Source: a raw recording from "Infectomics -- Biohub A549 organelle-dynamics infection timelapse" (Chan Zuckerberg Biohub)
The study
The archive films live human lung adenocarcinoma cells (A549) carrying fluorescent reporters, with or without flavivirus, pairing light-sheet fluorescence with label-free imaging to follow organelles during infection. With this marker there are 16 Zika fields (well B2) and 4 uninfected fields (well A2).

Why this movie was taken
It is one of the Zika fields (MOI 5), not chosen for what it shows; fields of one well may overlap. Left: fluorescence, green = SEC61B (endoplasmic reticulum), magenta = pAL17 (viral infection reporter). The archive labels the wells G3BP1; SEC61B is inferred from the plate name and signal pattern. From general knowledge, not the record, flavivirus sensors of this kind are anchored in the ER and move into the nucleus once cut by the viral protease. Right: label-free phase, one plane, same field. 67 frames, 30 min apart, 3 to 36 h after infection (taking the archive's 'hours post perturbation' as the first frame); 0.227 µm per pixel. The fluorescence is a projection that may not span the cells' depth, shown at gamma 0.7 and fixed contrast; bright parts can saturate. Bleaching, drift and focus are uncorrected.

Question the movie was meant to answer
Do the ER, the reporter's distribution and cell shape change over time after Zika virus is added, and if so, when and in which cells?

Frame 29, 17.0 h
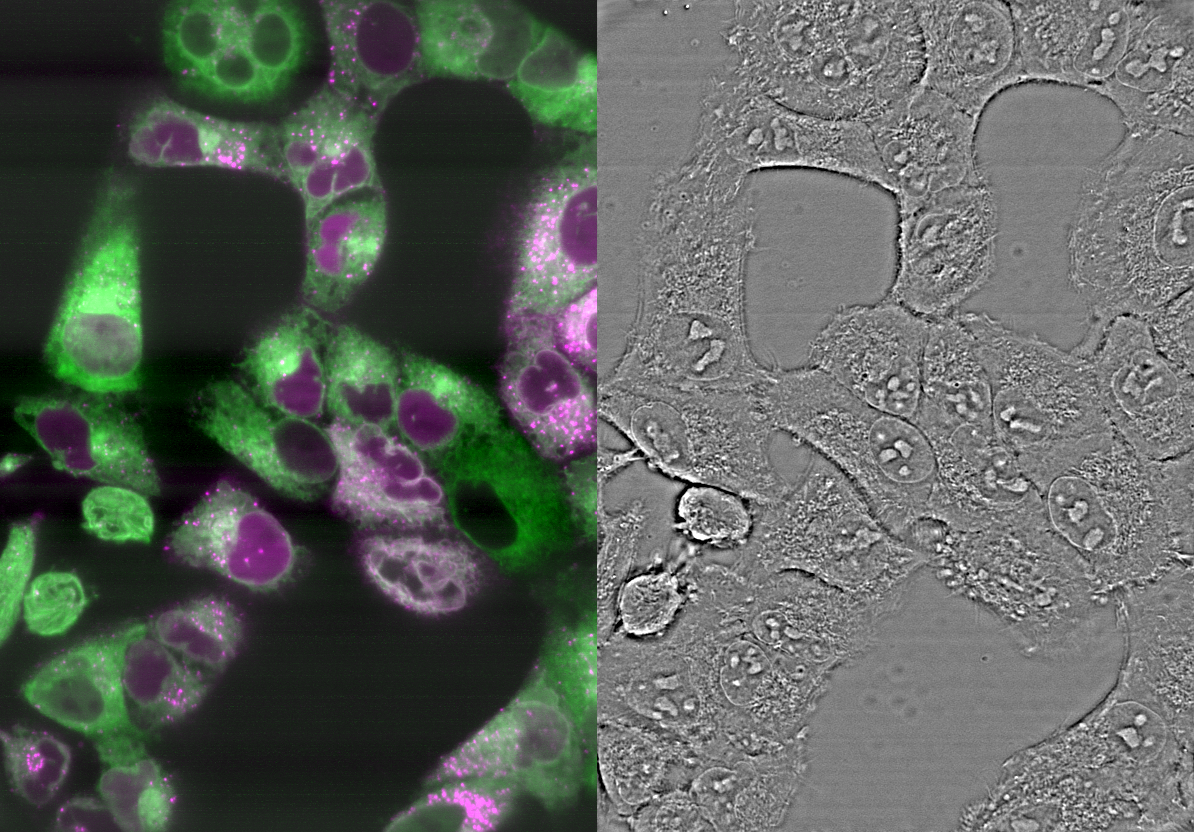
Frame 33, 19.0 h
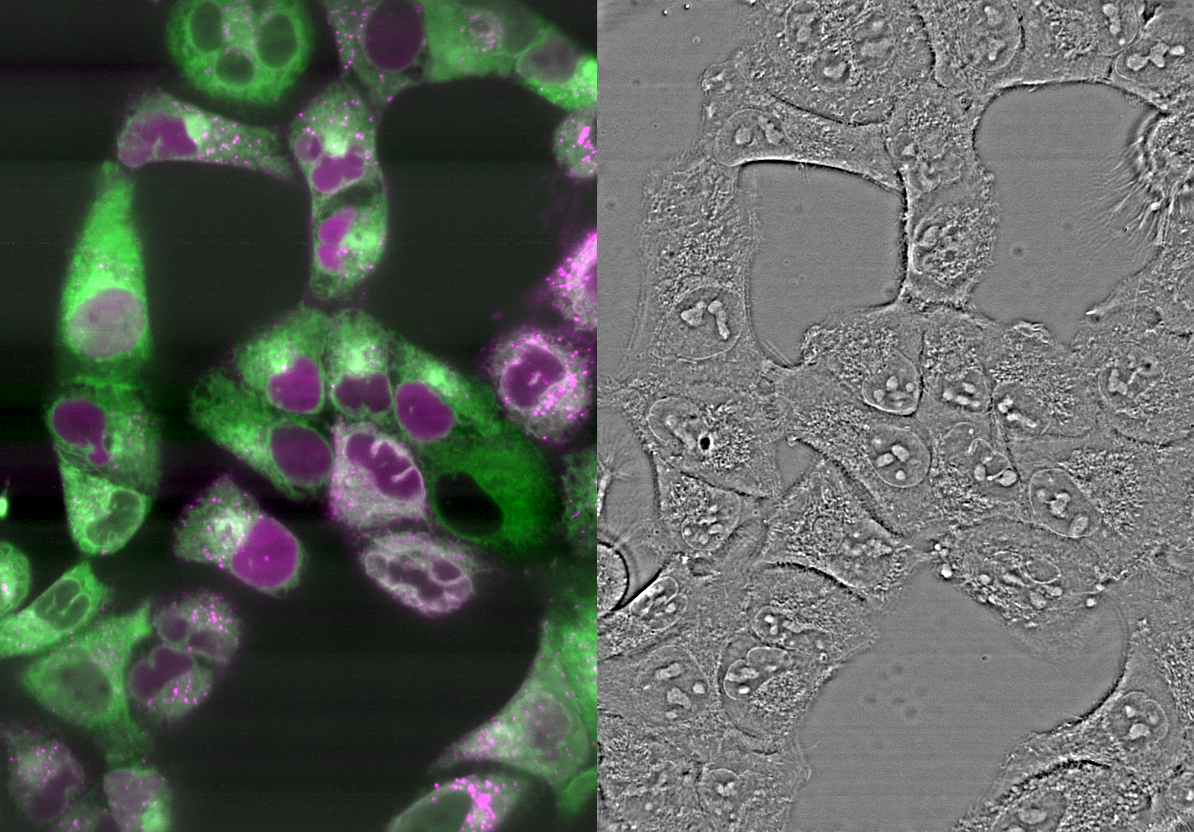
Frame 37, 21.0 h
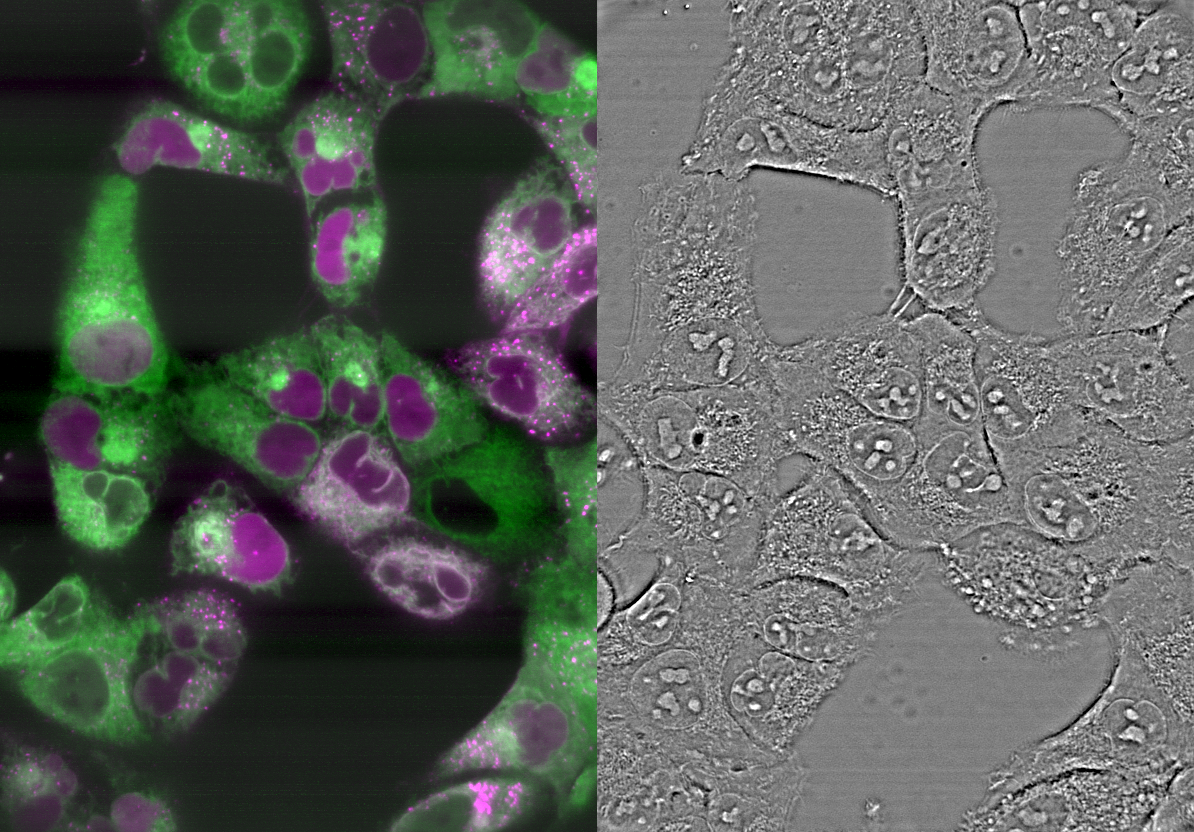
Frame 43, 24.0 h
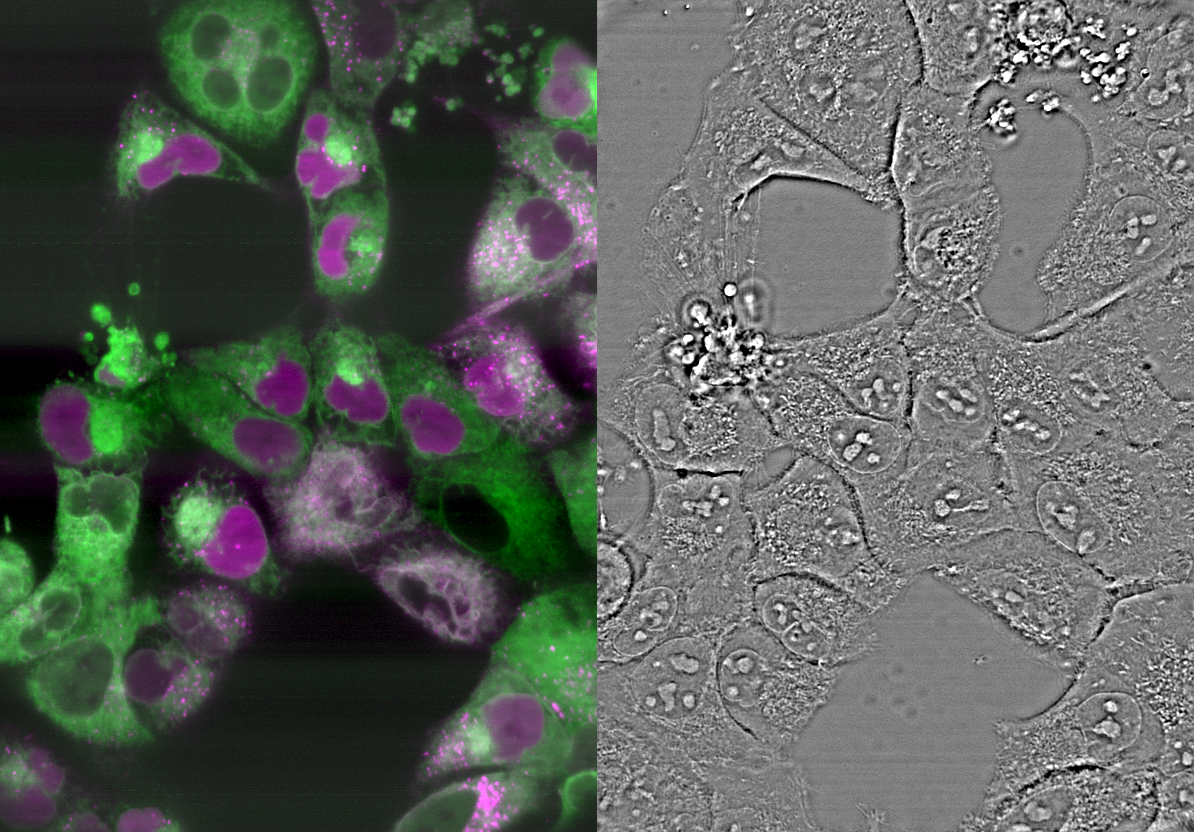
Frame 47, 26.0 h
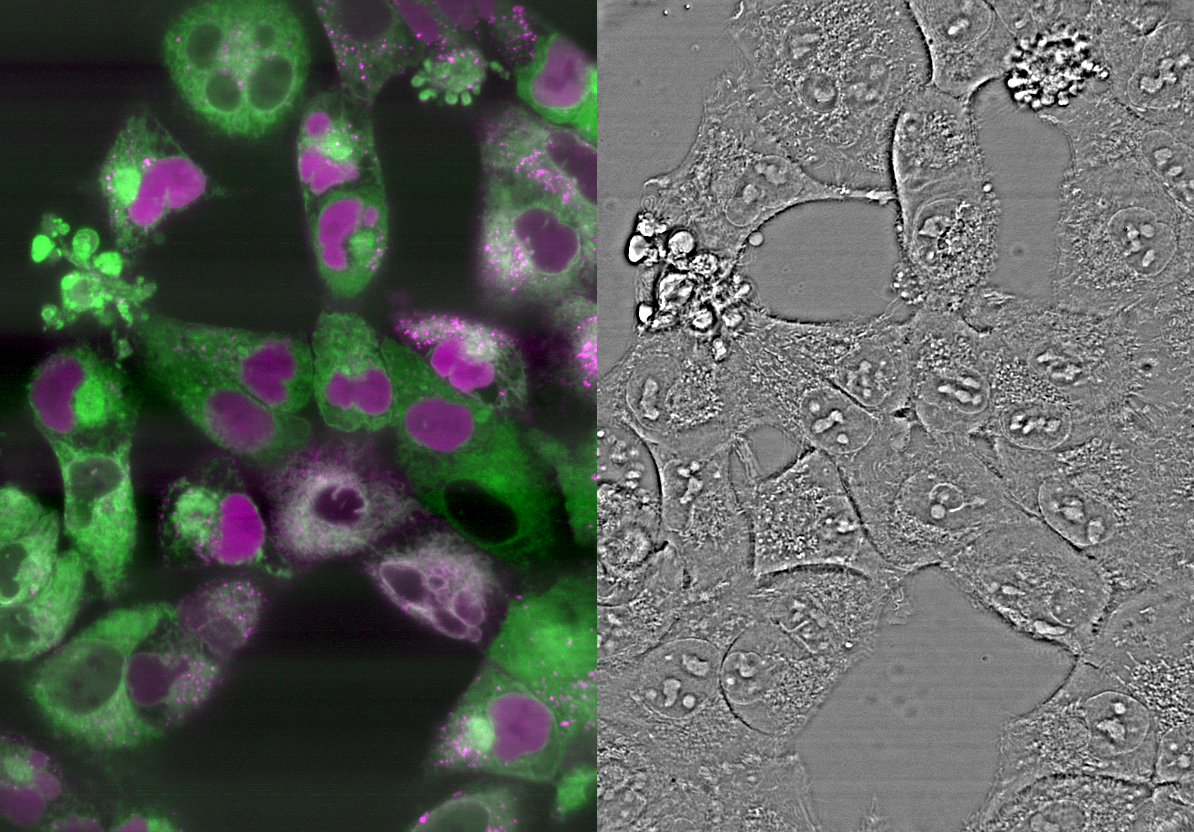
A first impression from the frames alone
The ER mass loses pAL17 relative to SEC61B as the nucleus fills. Until about 24 h this cell's ER and juxtanuclear mass carry both SEC61B and pAL17. From about 27.5 h the mass looks almost purely SEC61B-positive, with pAL17 confined to the nucleus and scattered puncta. Inference: the ER pool of sensor may be nearly all cleaved, or new full-length sensor is no longer made or is excluded from the remodelled membrane. The ER pAL17/SEC61B ratio could report protease with less dependence on expression than nuclear brightness, and its endpoint would say when the sensor is exhausted. The bilobed contracted cell may follow later, because its ER still holds clear pAL17 at 33 h.

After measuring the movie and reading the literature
Infected cells' ER loses the protease sensor
In nine of nine hand-picked Zika-exposed cells whose nuclei filled with the sensor, the endoplasmic reticulum ended with less sensor relative to an ER marker, against none of three unconverted cells and one of four uninfected cells.

Cleavage itself is untested here: there is no uncleavable sensor or protease-dead control. What is seen is sensor leaving the ER as nuclei fill.

The candidate starts with a reticular ER carrying both SEC61B and pAL17. From about 14 h its nucleus fills with pAL17 and the ER condenses beside it. With the display gamma undone, pAL17 in that mass falls from 570 to 115 between 13.5 and 36 h, while SEC61B goes from 552 to about 930 and back to 440; the ratio falls from 1.03 to 0.26. So the impression is a true loss, strengthened for some hours by SEC61B concentrating. The loss is gradual and the ratio halves by about 23 h.

In hand-drawn outlines of this one cell, the nuclear share of pAL17 climbs from 20% to 72%. To 29.5 h nuclear gain nearly matches loss elsewhere. After that both nuclear and total pAL17 fall, as does SEC61B, so late loss is not shown to be transfer. The periphery is depleted too.

Across three Zika fields of one well, 9 of 9 hand-picked converting cells end lower, 6 of them by more than half; 0 of 3 unconverted cells do. Among uninfected cells 1 of 4 also falls, by 38%, which overlaps the three weakest converters. The ER ratio alone therefore cannot classify a cell; ER loss together with nuclear filling separates these. At field level two Zika movies fall clearly, but the main field is no clearer than one uninfected field. A cell with almost no pAL17 shows negligible bleed-through.

I infer, at about 75%, that cleavage outpaces replacement of the anchored sensor. Reduced synthesis may contribute. Exclusion from remodelled membrane is disfavoured, though one early comparison of mass and periphery leaned towards it. The projection may omit depth, so sums are approximate; haze from the bright nucleus would hide the ER loss rather than create it.

Three parts of the first reading need correction. The mass is not sensor-free at 27.5 h and no clear endpoint is reached. The bilobed cell does not clearly lag; relative to its own start it is roughly in step. Starting ratios vary widely, so each cell must be its own reference.

No paper accompanies the archive. The nearest opened work, a dengue study with an ER-anchored reporter, reports nuclear arrival and perinuclear ER brightening; a coronavirus sensor used a nucleus/cytosol ratio normalised to an ER partner. Emptying of the ER is the expected other half of that readout. I did not find it plotted over time for Zika, so this is a useful but ordinary case.

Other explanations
1. SEC61B brightening alone: rejected for the candidate, where pAL17 falls 5-fold and SEC61B ends below its start. It adds to the look at about 17-24 h. In E1 SEC61B rose (717 to 847) while pAL17 fell (386 to 184), so part of its ratio change is SEC61B.
2. Bleaching, drift: unlikely as main cause. 3 of 3 unconverted Zika-well cells and 3 of 4 uninfected cells keep or raise the ratio, but U2 falls 0.78 to 0.48 and dimming of both channels is general.
3. Exclusion from the remodelled membrane: about 7% as main cause. Periphery is depleted too. Against that: at 21-26 h the mean ratio fell in the mass (0.68 to 0.42) but not in the periphery (0.72 to 0.76).
4. Less synthesis or faster degradation of sensor, without cleavage dominating: about 12%. The nuclear gain to 29.5 h argues against it as sole cause; the late fall of total pAL17 permits it as a contributor.
5. Nuclear entry without viral cleavage: about 5%; not separable here.

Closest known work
Nearest: PMC9640912 (opened), FlavER, an ER-anchored NLS reporter with an ER-lumen marker filmed in dengue-infected U2OS cells. Same: nuclear translocation from about 8 h, rising perinuclear ER signal, absent in mock. Differs: it quantifies reporter/ER ratio inside the nucleus and ER brightness, not reporter/ER ratio in the ER; 20-h imaging of dengue. Its Figure 7 caption (reporter, ER marker, merge over time) suggests the loss may be visible; figure not viewed.
PMC11203561 (passages opened): SARS-CoV-2 PLpro sensor; reticular signal lost as the nucleus fills, quantified as nucleus/cytosol normalised to an ER-retained red partner.
PMC12336820 (passages opened): nuclear kinetics of the same reporter family; dengue protease cuts sheet- but not tubule-localised substrates.
PMC10754076 (passages opened): Zika concentrates ER into perinuclear compartments.
Left as new: only the time course of ER depletion in single Zika-exposed A549 cells.

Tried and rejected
Measurements against or not supporting the reading: uninfected U2 ratio 0.78 to 0.48 and slope 0.48 to 0.18; main-field bright-ER ratio only 0.38 to 0.35 from frame 22, while an uninfected field fell 0.84 to 0.65; C3 rose to 0.74 before falling to 0.40; E2's ratio rose to 0.60 before falling to 0.41; unconverted P slope fell 1.08 to 0.75, while L rose 0.41 to 0.95; B and C2 slopes were already low at frame 22 (0.13, 0.16), so the slope does not independently confirm their loss; slopes go to -0.18 beside a bright nucleus. Nuclear medians late in the movie disagree: fixed-disc 430-490 and flat or rising, outline 448 to 392 and falling.
Rejected: the periphery's mean ratio as proof of exclusion; nuclear positions before about frame 20 (misplaced). First tracking in other movies failed on a coordinate error, redone in a check.
Not run: non-cleavable sensor, raw z-stacks, blind or automatic selection of cells.
Projection and processing: the projection may omit depth, and cell rounding or out-of-focus light could alter sums and shares, so the balance is approximate. A ratio within the same pixels is less exposed, though nuclear haze would raise, not lower, the ER ratio. Gamma was inverted, but clipping and black point were not recoverable. No frames were averaged.

